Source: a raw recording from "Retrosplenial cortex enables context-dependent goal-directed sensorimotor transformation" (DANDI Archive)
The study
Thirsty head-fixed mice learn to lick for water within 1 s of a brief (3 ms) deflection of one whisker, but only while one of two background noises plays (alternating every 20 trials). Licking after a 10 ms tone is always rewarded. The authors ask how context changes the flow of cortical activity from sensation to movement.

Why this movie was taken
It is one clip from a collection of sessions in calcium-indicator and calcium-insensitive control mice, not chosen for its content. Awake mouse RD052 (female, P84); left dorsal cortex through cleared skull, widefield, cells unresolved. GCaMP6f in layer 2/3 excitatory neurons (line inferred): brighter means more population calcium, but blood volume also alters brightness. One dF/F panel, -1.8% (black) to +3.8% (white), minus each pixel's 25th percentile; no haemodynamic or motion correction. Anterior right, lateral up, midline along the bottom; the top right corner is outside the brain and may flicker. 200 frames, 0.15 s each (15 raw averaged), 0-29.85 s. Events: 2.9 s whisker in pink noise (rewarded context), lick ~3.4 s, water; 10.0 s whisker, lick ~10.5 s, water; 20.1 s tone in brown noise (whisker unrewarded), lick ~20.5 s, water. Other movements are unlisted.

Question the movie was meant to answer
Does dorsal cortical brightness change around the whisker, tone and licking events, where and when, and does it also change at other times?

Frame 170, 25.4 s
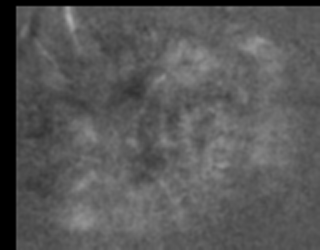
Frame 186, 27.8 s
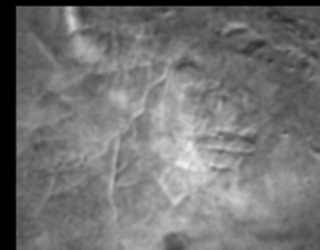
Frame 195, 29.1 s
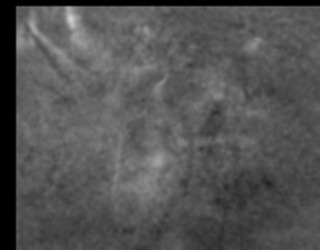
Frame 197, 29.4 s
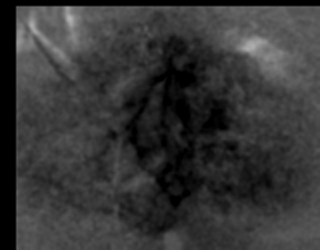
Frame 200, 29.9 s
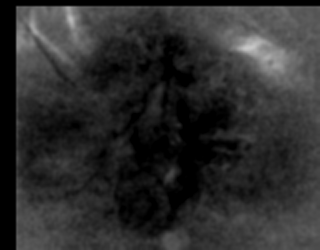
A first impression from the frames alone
Full lick-like sequence runs with no listed cue, lick or reward, and its blood-like darkening is very deep. Seen: a central-medial focus is up by about 27.3 s, ridges and midline brightness appear at 27.8-28.1 s, a posteromedial patch stands alone at 28.8-28.9 s, and the centre is at the display floor by 29.4-29.9 s. Order and sites match the three cued licks. Inference: movement and its feedback are enough to generate most of what an event-aligned average would call a cue or lick response. The focus rises before displacement is obvious, so some calcium may accompany movement preparation. An unlisted lick is possible.

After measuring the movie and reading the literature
Uncued movement leaves a partial lick-like brightness sequence
With no recorded cue, the imaged cortex of one mouse shifted, brightened and then darkened much as it did around three rewarded licks, but without the late shift seen after those rewards, and a mouse with a calcium-insensitive dye showed a similar bright-then-dark course.

Tests that would settle this could not be run: there is no lick trace, face video or blood-only channel, and baseline-subtracted frames cannot be registered. Licking, calcium and blood are inferences.

What is seen: at 27.75 s, with no listed event, the image shifts as it did at 3 of 3 cued licks (onset maps r 0.89-0.94, quiet null at most 0.37). Another uncued bout at 15.7 s does not match. An inter-trial lick or jaw movement is the likeliest source, but a matching shift does not identify a body part.

A focal patch then stands alone at 28.2-28.95 s, the strongest local contrast in the clip, while the displacement template is weak or reversed. The bright phase is not identical to the cued ones: its map correlates 0.77 with the tone trial but 0.53 and 0.34 with the whisker trials, at unmatched phases. Vessels and tissue darken from 29.1 s, with r 0.92 to 2 of 2 cued dark maps.

The first reading needs three corrections. The sequence is partial: a late displacement follows 3 of 3 cued bouts and is absent here. In this mouse's two movies it follows 5 of 5 cued, rewarded bouts and 0 of 3 unlisted ones; across mice, 6 of 8 rewarded, 0 of 2 cued unrewarded and 0 of 10 unlisted. The threshold was chosen afterwards, two rewarded bouts lack it, and reward is confounded with cue in this mouse. The darkening is not exceptional in mean depth (-0.80% against -0.74 and -0.70), although the clipped area is the largest, 8.5%. And the early focus is within ordinary fluctuations.

The GFP mouse had unlisted displacement, brightening and a dark trough, so much of the slow course can arise without calcium. Its focal contrast rose by 0.07-0.47 in 4 of 4 bouts, against 1.0-3.3 in 8 of 8 unlisted GCaMP bouts, which favours some calcium in the patch. This is one control mouse, and one cued GCaMP bout rose only 0.53. Bright-dark episodes also occur with almost no displacement, so that course is not lick-specific.

Processing could contribute: 0.15 s averaging blurs individual licks and short-lead activity, uncorrected motion makes the ridges, baseline subtraction and clipping distort depth, and the excerpt ends before recovery. They cannot readily explain a focal patch at low displacement.

The passages read describe stimulus-aligned averages, not this episode; the paper's early, averaged result is not tested here. The nearest opened paper, PMC12119086, already shows movement-linked GFP changes; PMC8285666 found control signals smaller than calcium signals. What is left is a descriptive instance.

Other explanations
1. Non-lick body or limb movement that moves the image as licking does. SEEN: only displacement; the patch lies between the supplied whisker, jaw and retrosplenial positions (limb cortex inferred). FOR: the match identifies displacement, not body part. AGAINST: the 15.7 s bout shows that not every movement matches. About 30%.
2. Displacement and blood only, no calcium (a statement about the signal, compatible with either movement). FOR: GFP course of similar size. AGAINST: larger focal rise in 8 of 8 unlisted GCaMP bouts than in 4 of 4 GFP bouts; one control mouse. About 20%.
3. Preparatory activity detectable from 27.3 s. AGAINST: inside the quiet range. About 5%.
4. Unlisted trial or stimulus. AGAINST: the record lists no-stimulus trials too. About 3%.
5. Splice or display artefact. AGAINST: no duplicated frames (minimum difference 0.14%), repeats in other movies. About 2%.

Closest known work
Nearest, PMC12119086 (opened in passages): GFP widefield and two-photon changes at locomotion and visual onsets, attributed to haemodynamic occlusion. Same: calcium-independent fluorescence change with self-initiated movement. Differs: locomotion; no lick-like displacement or late component. Left over: only the per-clip description and the late-displacement contrast.
PMC8285666 (opened in passages): whisker-lick task; tdTomato controls show negative signals about 1 s after the visual stimulus and positive midline/frontal ones. It reports these as significantly smaller than RCaMP, which limits the blood reading. Trial-aligned.
PMC9671502 (opened in passages): widefield activity before self-initiated pulls, licks and paw movements; no haemodynamic correction available; the authors expect little haemodynamic contribution from GFP mice, against my emphasis.
PMC7332290 (opened in passages): spontaneous, movement-triggered and lick-task mesoscale GCaMP.
PMC8324299 (abstract only): widespread movement-related cortical activity.

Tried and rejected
Preparatory rise at 27.3 s: within quiet fluctuations. Exceptional depth: not in field mean or central drop, though clipped area is largest and the floor hides depth. Full equivalence with cued trials: late displacement and dark corner absent. Corner darkening as a reward marker: rejected, because its darkest 5% also reaches the floor in some unlisted 758 bouts. Bright-dark course as lick-specific: rejected. Late displacement as a general reward marker: 6 of 8, so limited to RD052. Template-matching in 609: not testable. Registration not possible because baseline-subtracted frames hold no anatomy. Cross-movie map correlations carry little weight: skulls unaligned, bright-map phases unmatched. Low r between the focal patch and whisker-trial bright maps in the same mouse (0.53, 0.34; tone 0.77) goes against an identical bright phase.

